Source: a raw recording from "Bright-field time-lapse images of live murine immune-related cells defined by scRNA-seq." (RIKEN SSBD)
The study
The depositors filmed single live mouse cells in bright field, then isolated each with an automated cell picker and profiled it by single-cell RNA sequencing, which gave its type. One set covers three cell lines (T cell, leukemia, hematopoietic progenitor); the other covers primary peripheral blood mononuclear cells (CD4+ T, CD8+ T and B cells).

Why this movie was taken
It is one of many single-cell recordings in a collection pairing live label-free images with a sequencing-defined type; it was not chosen for a particular event. It shows one primary blood B cell. Genotype, medium, temperature and substrate are not given; no treatment, stimulus or control is recorded. Nikon Ti2-E, inverted, 20x objective, transmitted light, one focal plane. Grey level is optical contrast and depends on focus; there is no reporter. Single panel, 30 frames, 1 min apart, 0 to 29 min, no printed clock or scale bar. The field is a 32 x 32 µm crop, enlarged 4x (bicubic) to 400 x 400 px (0.08 µm per pixel), with fixed contrast and no frames dropped or averaged. The crop appears re-centred on the cell in each frame (inferred), so travel cannot be measured. Any other cell in view is of unknown type.

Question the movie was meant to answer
None is stated for this movie; a neutral one is how do this cell's outline, size, internal texture and optical contrast behave over 29 min, and does anything change?

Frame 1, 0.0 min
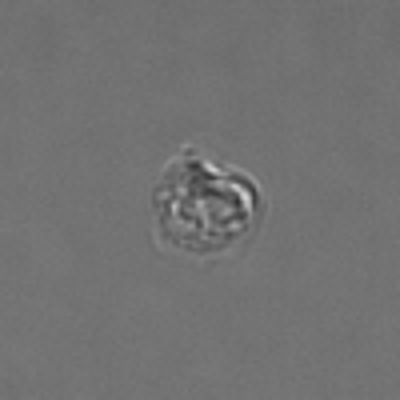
This is a single primary mouse B cell from blood, typed by sequencing after filming. Most circulating B cells are quiescent: a large nucleus of condensed chromatin fills the cell, leaving a thin rim of cytoplasm with a few mitochondria and vesicles. Beneath the membrane, a cortex of actin and myosin, tethered by ERM proteins, holds tension and supports short microvilli. Local remodelling of that cortex lets a B cell ruffle, bleb or polarise, and in other work antigen or chemokine drives such changes. No stimulus is recorded here, but isolation and handling may themselves have primed the cell, so the movie shows what it does without a known cue, through refractive differences alone.

At the start the cell is about 8 to 9 µm across, slightly large for a resting mouse lymphocyte, perhaps because it has flattened a little. It is not a smooth sphere: one side bulges as a rounded shoulder with strong edge contrast, a shallow indentation lies beside it, and a tiny knob projects next to that. The opposite margin is thin and faint. This asymmetry suggests an uneven cortex, with a ruffle or bleb on one side. The coarse interior probably combines chromatin and organelles, which cannot be separated here. A membrane boundary seems intact, but one frame cannot distinguish active protrusion from early damage.

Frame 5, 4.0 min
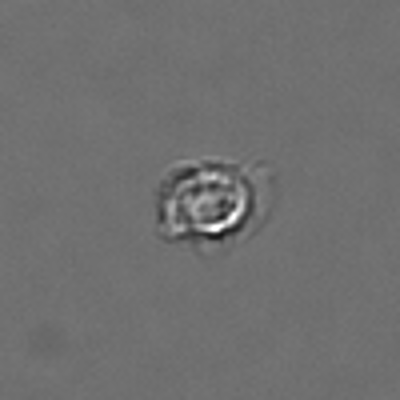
The B cell is remodelling its cortex vigorously, with a new outline every minute. By 1 min a thin, smooth crescent, about 1 µm wide and free of visible organelles, skirts one side. At 2 min the body is a wedge with one straight edge and wispy corners, and at 3 min a rounded knob and a short spike project from one end. Now the body is a compact oval of about 7.5 by 6 µm, with a faint veil beyond one flank and a blunt corner opposite.

The cell is also travelling: the fixed background pattern slides past it by about 6 to 14 µm each minute, in a nearly constant direction. Rounded B cells filmed in the same collection travel as fast with hardly any change of outline, so medium or image drift is a likelier carrier than crawling, and drift alone need not deform a cell. A carried cell may still roll, which could explain some changes of position.

The thin sheets probably form by Arp2/3-driven actin branching, while myosin II contraction draws in the body; flattened, pressure-driven blebs could look similar. The narrower, higher-contrast body suggests rounding into a thicker shape, though focus could contribute. Repeated, reversible protrusion with a sharp boundary favours a living, motile cortex over the early damage I left open.

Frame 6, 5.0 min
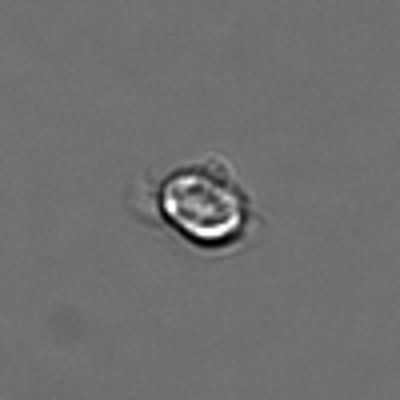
The B cell has swapped its protrusions for new ones within a minute, while its body drew in to a smoother oval of about 7.5 by 5.5 µm. The blunt corner and the veil beside the opposite flank are gone. A faint sheet now reaches roughly 2.5 µm from the end that carried the corner, a smaller flap lies at the other end, and a rounded lobe about 2 µm wide, with some internal texture, sits on one long side.

Protrusion at several sites at once suggests that the cortex has not settled on one front and rear. Local Rac-driven actin assembly could make the sheets, while the lobe may be a bleb or a folded ruffle. Myosin tension probably smooths the body between them. A roll of the cell could also bring existing flaps into view, and one-minute sampling cannot exclude it. The stronger rim fits a rounder, thicker body, but a small focus shift would do the same.

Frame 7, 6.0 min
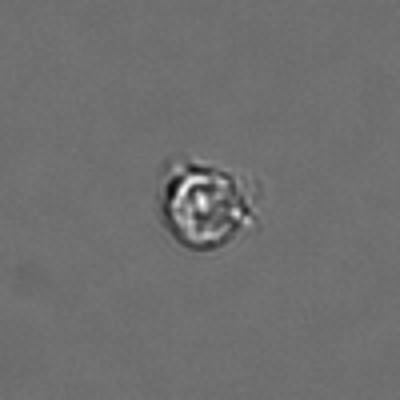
The B cell has pulled in its large protrusions and rounded up, which suggests cortical tension briefly outweighed outward actin growth. The long faint sheet and the textured lobe are both gone, and the oval body is now nearly circular, about 6 to 6.5 µm across. Protrusion has not stopped. A small pointed corner carrying two compact refractile spots, with a faint flap beside it, juts from one side, and a tiny knob interrupts the rim on the opposite shoulder. The spots could be vesicles, or folded membrane left by a retracting sheet.

Myosin II contraction with actin disassembly could clear the sheets within a minute, but a roll of the cell could hide them underneath. The interior is also rearranged, with a new central bright patch, which fits a roll or a focus change better than a nuclear change. The rim weakened as the outline rounded, so my earlier use of rim strength as a sign of rounding is unreliable.

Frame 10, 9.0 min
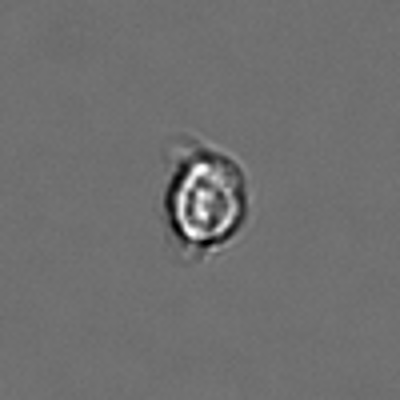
The B cell opened out and then drew itself in again, so the rounding at 6 min was a passing phase. By 7 min the near-circle has become a slightly elongated, uneven body of similar area, with a flap at one end and short spikes along a margin that has lost its smooth curve. At 8 min it is wider and angular, about 8.5 by 6.5 µm, with a rounded lobe opposite a blunt point. One minute later it is a compact oval of about 7.5 by 6 µm, its long axis turned roughly a quarter.

Actin-driven spreading probably alternates with myosin-driven contraction, although a roll could account for the turned axis. The low contrast at 8 min fits a flatter cell, but focus may contribute. The first frame was similarly large and low in contrast, which fits flattening there too without proving it. Now a faint sheet extends 1.5 to 2 µm from one end, a small tuft marks the other, and a grainy lobe bulges from one shoulder, so there is still no settled single front.

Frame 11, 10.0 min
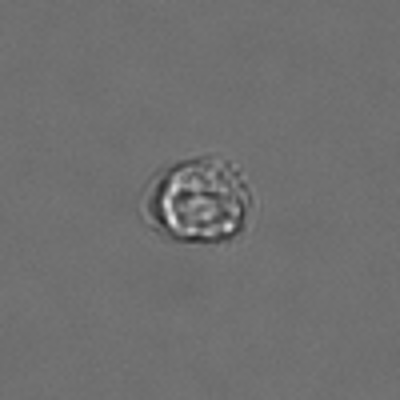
The B cell has loosened and broadened again, and its grainy shoulder has probably spread into a wide cap. The 7.5 by 6 µm oval is now a body about 7 µm across in both directions, with weaker contrast all round. The cap covers the side that bore the lobe, and its margin breaks into small beads and folds, as a ruffled or microvillus-rich cortex would. A dark band about 4 µm long separates it from a rounder, smoother-bounded region.

The rounder region may be the nucleus, and the cap cytoplasm with vesicles and mitochondria pushed to one side. That would fit a bulge filled with organelles better than a simple fluid-filled bleb, but a fold or focus change could also make the band. The end sheet and opposite tuft have gone, and a smooth crescent about 1 µm wide now skirts another flank, so protrusion has moved again. Local cortical relaxation and new actin assembly could explain both changes, as could a roll.

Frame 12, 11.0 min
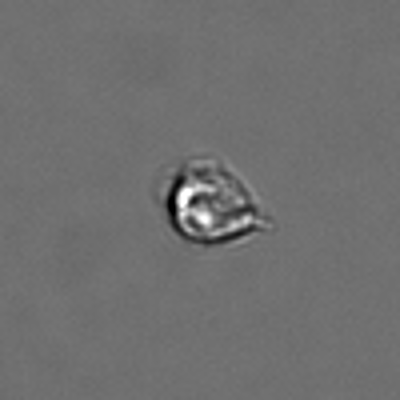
The B cell has pulled itself into a teardrop, its clearest polarised shape in these notes. The body, still about 7 µm across, tapers to a corner bearing a thin process about 1.5 µm long, while the opposite side is a smooth, high-contrast curve. The beaded cap margin has become a nearly straight flank, probably as cortical tension or stretching toward the corner flattened its folds. The flank crescent is gone, and a small, faint flap about 2.5 µm wide now sits on the former cap side.

The process could be a new filopodium, a uropod-like tail or gathered, retracting membrane. A retraction fibre held at one spot on the dish is unlikely to have lasted the whole minute, since the cell moved about 18 µm against the background in that time, far more than the fibre's length. The process also points well off the line of travel, so it does not simply trail. The flap does not lie opposite it either, so a front-rear axis remains unproven. The dark band has become a hook and the rounded region has lost its boundary, which weakens my reading of that region as the nucleus, though focus may contribute.

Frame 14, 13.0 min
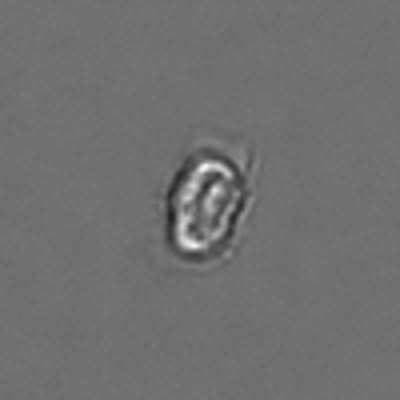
The B cell lost its teardrop polarity within a minute and then stretched along a new axis, so the tail did not mature into a stable rear. By 12 min the body was a compact D, about 7 µm across. It had a smooth arc along one margin and, opposite, a grainy lobe beside a notch with wispy membrane outside it. Now it is an oval of about 9 by 5.5 µm, and the lobe and notch are gone.

Myosin II tension around the middle, with slack cortex at the ends, could drive this elongation. A simple roll explains it only if a long axis had been hidden in depth. Migrating lymphocytes also elongate, but the two ends here look similarly blunt, with no clear leading sheet. One thin process, about 1.5 µm long, stands off the shoulder near one end. The internal dark band now runs parallel to the long axis, perhaps a nuclear edge or fold deformed with the body, though focus may contribute.

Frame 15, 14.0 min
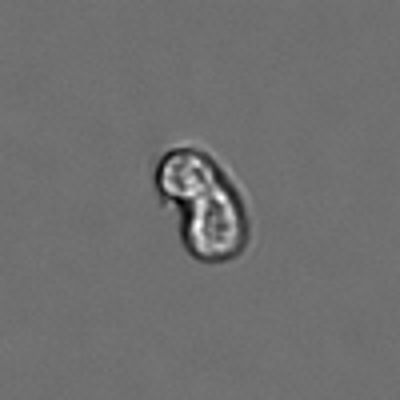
The B cell has tightened around its middle, dividing the blunt oval into two rounded lobes joined by a waist. It is now about 10 µm long and bent. The smaller lobe is about 4.5 µm wide, the larger about 5 µm, and the waist about 3.5 µm. This supports the mid-body contraction I proposed at 13 min, and a simple roll of the oval would not easily produce it.

The notch is deep on the concave side and shallow on the convex one, so myosin II was probably more active on one flank, pushing cytoplasm into both ends. Both lobes have textured interiors, so neither looks like an empty bleb, but which holds the nucleus is unclear. Division is unlikely, since no mitotic stage was seen and the constriction is lopsided. Projected area is roughly unchanged, which fits one cell redistributing its contents.

The shoulder process and long internal band are gone, leaving a smoother margin with a small tuft in the notch and a faint fringe along the convex flank. Migrating lymphocytes can show such waists, but no leading sheet marks a front.

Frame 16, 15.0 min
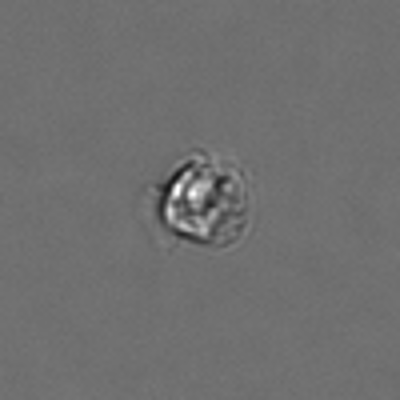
The B cell has released its waist and merged both lobes into one broad body within a minute, so the constriction was transient, further evidence against division. The 10 µm bent shape is now about 7 to 7.5 µm across. Myosin II tension at the middle probably relaxed, letting cytoplasm flow back together, although folding or an end-on roll of the bent cell could contribute.

The new body is strongly asymmetric. One flank keeps a smooth, high-contrast edge, while the opposite side thins into a grainy, low-contrast apron about 2.5 µm wide with a rounded margin. Actin-driven spreading on that side, with a tauter cortex opposite, would explain this, and dark patches between the two may be folds or the edge of the thicker region. It resembles a front and rear, but a short spike and a faint veil also lie outside the taut flank, and a small knob projects at one end. Focus could exaggerate the contrast difference, so polarity remains provisional.

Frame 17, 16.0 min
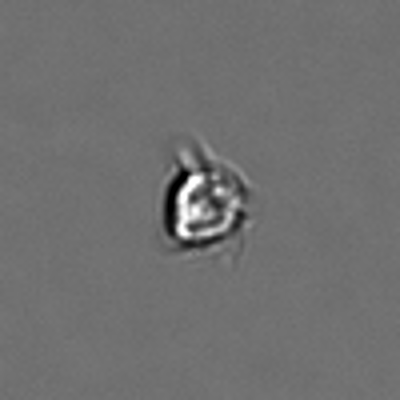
The B cell has withdrawn much of its apron and pulled its body into a compact, squarish D about 6.5 µm across, so the front-rear arrangement suggested at 15 min did not hold. The lower-contrast, grainy zone survives only toward the end bearing the new protrusion. Along the rest of the former apron, a firm edge now bounds the body, with wispy folds outside it that may be membrane left as the sheet drew in. Myosin II contraction with actin disassembly would explain this.

At the end that carried the small knob, the cell now extends a blurred process about 2.5 µm long and 2 µm wide, with streaks along its length. It could be a ruffle or folded sheet growing from the knob, and its blur suggests that it tilts out of the focal plane. A roll could instead have swung existing membrane into view. The much stronger rim fits a thicker, rounder body, but a focus shift could also produce it.

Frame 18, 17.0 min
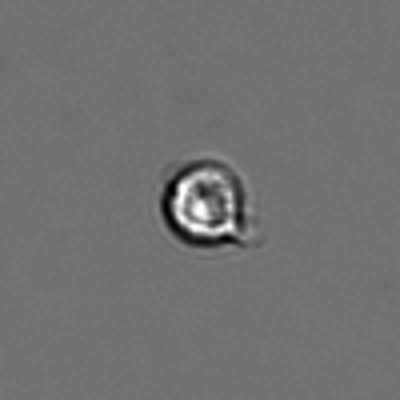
The B cell has drawn in nearly all its protrusions and rounded up, so contraction again seems to have overtaken outward actin growth, as at 6 min. The squarish D is now an almost circular body 6.5 to 7 µm across, and the streaked process at its end has gone within a minute, so it did not become a lasting front. Cortical myosin II tension with actin disassembly would produce such an even curve, although a roll could hide flaps underneath.

One site escapes the rounding: where loose folds lay outside the former apron, the cortex now tapers into a pointed process about 1.5 µm long, with a faint flap beside it. The folds may have been gathered into a spike or small tail. The cell moved about 5 µm against the background over the last minute, roughly toward the side bearing the process, so it is not dragged behind like a fibre pulled from an adhesion. The 11 min tail vanished within a minute, so this one does not yet establish a rear. A ring about 4 µm across inside the cell could be the nuclear edge, but an optical fringe parallel to the rim would look similar.

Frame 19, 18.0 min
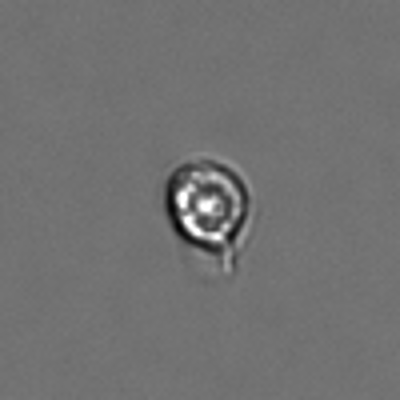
The B cell has held its rounded form and shows a single tail-like process for a second minute, which the 11 min teardrop did not do. The body, about 6.5 by 7.5 µm, now tapers slightly toward a straight stalk about 2 µm long and just under 1 µm wide. The stalk points roughly 60° from its earlier direction. If it is the same process, it swung with its patch of cortex or the cell turned; a new process replacing the old one cannot be excluded. A pivot around a fixed adhesion is unlikely, because the cell moved about 15 µm against the background in this minute. The stalk points along that travel, so it is not a trailing tail.

The faint flap has gone from its former side, and a veil now lies on the stalk's other side. A simple in-plane turn would not do that, so membrane was probably redeployed there, or the cell rolled. High cortical tension elsewhere would keep the remaining outline smooth, but no sheet opposite the stalk marks a front.

The inner ring persists more clearly. It sits off-centre beside a grainy shoulder, which slightly favours an internal structure over a pure rim fringe, though focus still matters.

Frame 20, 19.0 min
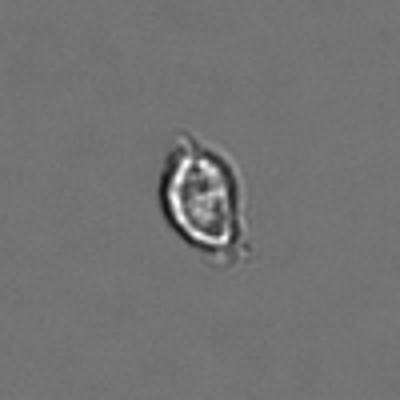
The B cell has lost its rounded form and its single-tail arrangement, stretching into a pointed lens about 8 by 5.5 µm. Uneven cortical tension probably narrowed the middle and pushed cytoplasm toward both ends, as proposed at 13 min, although a roll could expose a longer profile.

The former stalk site now carries a faint rounded flap about 2.5 µm wide, and a refractile speck lies just beyond it. The speck could be the stalk's collapsed tip, a shed membrane fragment or the end of a fibre too thin to resolve. At the opposite end, a forked process about 1.5 µm long splits the rim. It is probably newly grown or gathered from folded membrane, but a half-turn of the cell could have carried the old stalk there. Either way, the tail did not define a stable rear.

The inner ring has broken into irregular patches, which weakens my preference at 18 min for a real internal structure; an optical fringe of the rounded body now seems at least as likely.

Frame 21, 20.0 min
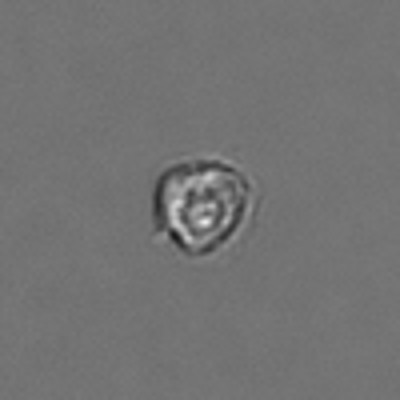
The B cell has relaxed from a pointed lens into a broad, heart-shaped body about 7.5 to 8 µm across, so the stretched form lasted no more than about two minutes. It shortened and widened with little change in projected area, by a tenth at most, which fits cytoplasm flowing back from the ends as cortical tension evened out. Contrast has dropped all round; some flattening, a lens rolled onto its broad face or a focus shift could each do that.

The forked process, end flap and speck are gone. A shallow notch in the rim may mark where the fork was drawn in. Beside it, a smooth shoulder with a pale, organelle-poor zone about 1.5 µm wide has bulged out, perhaps a broad bleb or a newly spread lamella. A small spur, about 1 µm long, remains at the shoulder's base.

The inner ring, about 4 µm across, is back and does not follow the rim at this shoulder. That shifts the balance from my 19 min fringe reading toward an internal structure, possibly the nuclear edge.

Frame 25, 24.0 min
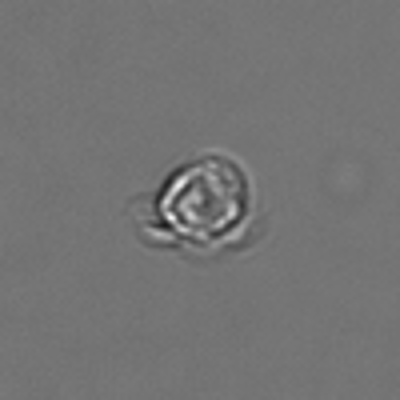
The B cell has gone through another contraction and has now begun protruding again, this time mainly along one side. By 21 min it was a compact, triangular body with a taut, straight flank ending in a wispy corner, and the pale shoulder had gone. It then rounded to about 7 µm across and stayed nearly round through 23 min, with only small tufts and faint veils outside the rim. Cortical myosin II tension probably dominated during this phase, as in the earlier roundings.

Within the last minute the body broadened to about 7.5 µm and became angular. A refractile flap extends roughly 2 µm from one corner, and fainter sheets continue around the adjoining margin. Local Arp2/3-driven ruffling could produce them, although a roll may have exposed membrane hidden beneath the cell. Their clustering resembles a front, but persistence is untested.

The inner contour now follows the angular rim, as it did along the straight flank at 21 min, so my 20 min preference for a nuclear edge over an optical fringe was too strong.

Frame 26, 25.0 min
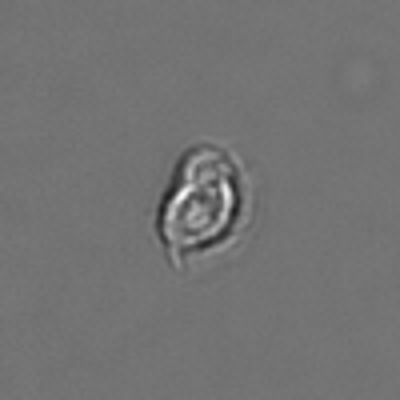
The B cell has reshaped along one axis, and the clustered sheets that resembled a front at 24 min did not persist. Its angular body is now about 8.5 to 9 µm long and 5.5 to 6 µm wide. The grainy shoulder has pushed out as a rounded, lower-contrast lobe about 4.5 µm wide, set off by a shallow indentation on one flank. At the opposite end, the refractile flap has given way to a thin process about 2 µm long, near the same corner but pointing elsewhere.

Myosin II contraction of the larger part could drive cytoplasm into a slack end, while the flap collapses into a spike or small tail, although a roll could contribute. For once a bulging end lies opposite a tail, as in a migrating lymphocyte. The cell nevertheless shifted about 8 µm against the background in the last minute toward its tail end, so the lobe is not leading it; the axis looks like a shape change in a drifting cell rather than crawling. A faint veil along one flank shows that protrusion is not confined to the lobe.

The nucleus probably fills the larger part, but the inner contour again parallels the rim, so it cannot confirm this.

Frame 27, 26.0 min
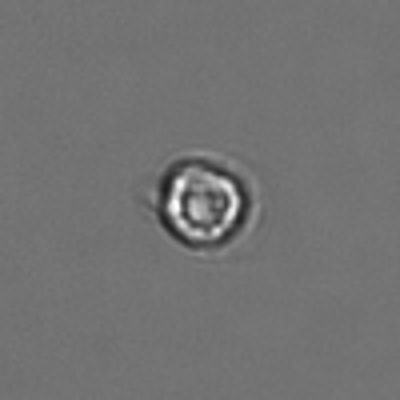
The B cell has drawn its lobe back into the body and rounded up again, so the opposed lobe and tail of 25 min lasted no more than about two minutes and did not become a stable migration axis. The long body is now nearly circular, about 7 to 7.5 µm across, with the flank indentation gone and only a slightly flattened shoulder left. Its projected area is roughly unchanged, which fits cytoplasm flowing back from the lobe as tension evened out around the cortex, probably through myosin II. An end-on roll of the elongated cell could contribute, but alone should have reduced the area.

The thin process has left its former site. A fainter one, about 1.5 µm long, stands off the rim roughly 60 to 70° away, perhaps the same fibre swung with the cortex or a new one. The stronger rim and clear inner ring parallel to it favour an optical fringe, so the ring still cannot locate the nucleus.

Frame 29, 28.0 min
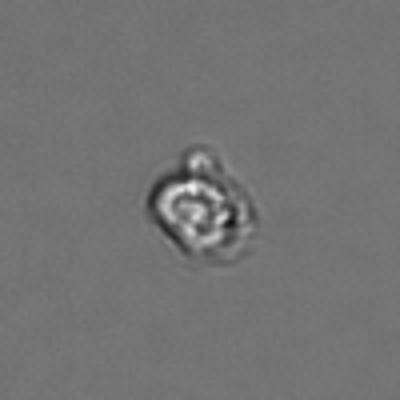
The B cell has broken out of its rounded state into renewed protrusion, first with a cap and a spiky process, then with a knob and a broad sheet. At 27 min a grainy, low-contrast cap about 1.5 µm deep covered one flank. A process about 2.5 µm long, with a tuft beside it, stood nearly opposite the 26 min fibre, so it was probably new unless the cell rolled.

By 28 min the process is gone and a folded, faint sheet about 1.5 µm wide skirts that side, perhaps actin-driven spreading that took in the spike and tuft. A rounded knob, about 2.5 µm across, juts from the former cap side behind a narrow neck. It could be a bleb pushed through weakened cortex, or the cap gathered by contraction. A smooth, taut flank faces the sheet, as at 15 min, but that layout did not last then. The inner ring follows the thick body rather than the cap or sheet, which fits either the nucleus or a fringe of that body.

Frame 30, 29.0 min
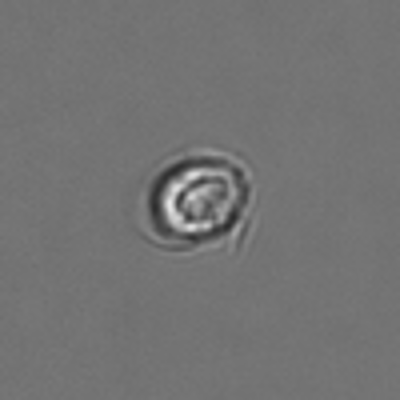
The B cell has ended the movie by contracting again, drawing both its knob and its folded sheet into a smooth oval of about 8 by 6.5 µm. The knob's neck has vanished and no detached fragment is visible, so it was probably reabsorbed rather than shed. A bleb would do this as actin and myosin II rebuilt the cortex beneath its membrane, and in T cells a bleb retracts within about half a minute (PMC7028084), but a gathered ruffle or a roll could look similar.

Protrusion persists at low level. A straight, streaked process about 2 to 2.5 µm long slants off the former sheet side, perhaps the sheet's folded remnant. A faint crescent less than 1 µm wide skirts the former taut flank, another sign that the layout at 28 min did not last. The inner contour largely parallels the continuous but only moderately contrasted rim, so it still cannot identify the nucleus.

Over 29 min the cell repeatedly reshaped without settling on a front, dividing or visibly losing its boundary, which fits a viable, dynamic cortex. Meanwhile it was displaced by nearly 300 µm against the background, mostly one way, as round B cells in the same collection also were for part of their recordings, so drift probably carried it. Whether the reshaping was spontaneous or caused by handling remains unknown.

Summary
A blood B cell shapes itself with a thin actin-myosin cortex. Actin assembly probably pushes out sheets and spikes, and myosin II tension probably pulls the body round, but this label-free movie shows only the outcome. The cell began as an uneven body of 8 to 9 µm (0 min), then shifted small sheets, lobes and spikes from site to site. It rounded up at 6 min, opened out by 8, became a compact oval (9 min), broadened with a beaded cap (10 min), and formed a brief teardrop at 11 min. It then stretched (13 min), pinched into two lobes (14 min) and merged again (15 min). A compact body with a streaked process (16 min) rounded up with one tail-like process (17 to 18 min), became a lens (19 min) and relaxed into a heart shape (20 min). It rounded again (22 to 23 and 26 min), with bursts of protrusion between and after, and ended as a smooth oval (29 min). It never settled on a front and rear, and did not divide or visibly rupture. All the while it was displaced against the background, probably by drift.

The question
The movie answers this largely. The cell's outline clearly changes almost every minute and reversibly: compare the asymmetric body at 0 min, cap at 10, compact D at 16, heart at 20 and oval at 29 min. Its long dimension ranges from about 6.5 to 10 µm, and neither that nor its projected area shows a clear trend once contrast is allowed for, so the cell redistributes its contents rather than steadily growing or shrinking; volume is unmeasured. Texture and contrast also change, low at 0, 3, 8 and 10 min and strongest at 5, 9 and 16 to 18 min, but focus, thickness and rolling cannot be separated. The inner ring cannot be assigned to the nucleus. The fixed background pattern shows a net displacement of about 290 µm in 29 min, typically 12 µm per minute and mostly one way. That outpaces naive B cells in follicles, about 8 µm per minute (PMC9627044), and two rounded B cells in the collection also travel 10 µm per minute or more for part of their recordings, so drift is likelier than migration; image drift cannot be fully excluded. One of those cells stayed nearly circular while travelling and another B cell also reshaped repeatedly, so the remodelling is neither an automatic result of drift nor unique to this cell. Its cause remains unanswered.

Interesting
1. The cell rounded repeatedly (6, 17 to 18, 22 to 23, 26 min). This could reflect pulses in the RhoA-myosin II system, which in endothelial cells fires excitably during retractions, with myosin II arriving about a minute later (PMC11378911), or irregular fluctuation. Repeated rounding is fairly certain, but a rhythm is doubtful with so few episodes. Film many cells for hours at 5 s intervals, with and without blebbistatin.

2. A lopsided waist formed and vanished between 13 and 15 min. It could be a local myosin band squeezing cytoplasm between lobes. I am confident of the shape, less so of the cause, since folding may contribute. Image fluorescent myosin light chain, F-actin and a DNA dye in three dimensions.

3. Front-and-tail layouts (11, 15, 25, 28 min) collapsed within about one or two minutes, and displacement did not follow them: at 15 min the cell had shifted toward its taut flank and at 25 min toward its tail. The polarity machinery may be active but unstable without a guiding cue or firm adhesion. I am moderately sure of the short lifetimes, though rolling of a drifting cell could mimic turnover. Compare cells on ICAM-1 and on a non-adhesive surface, with and without CXCL12 or CXCL13, in uncropped fields with inert beads to report drift.

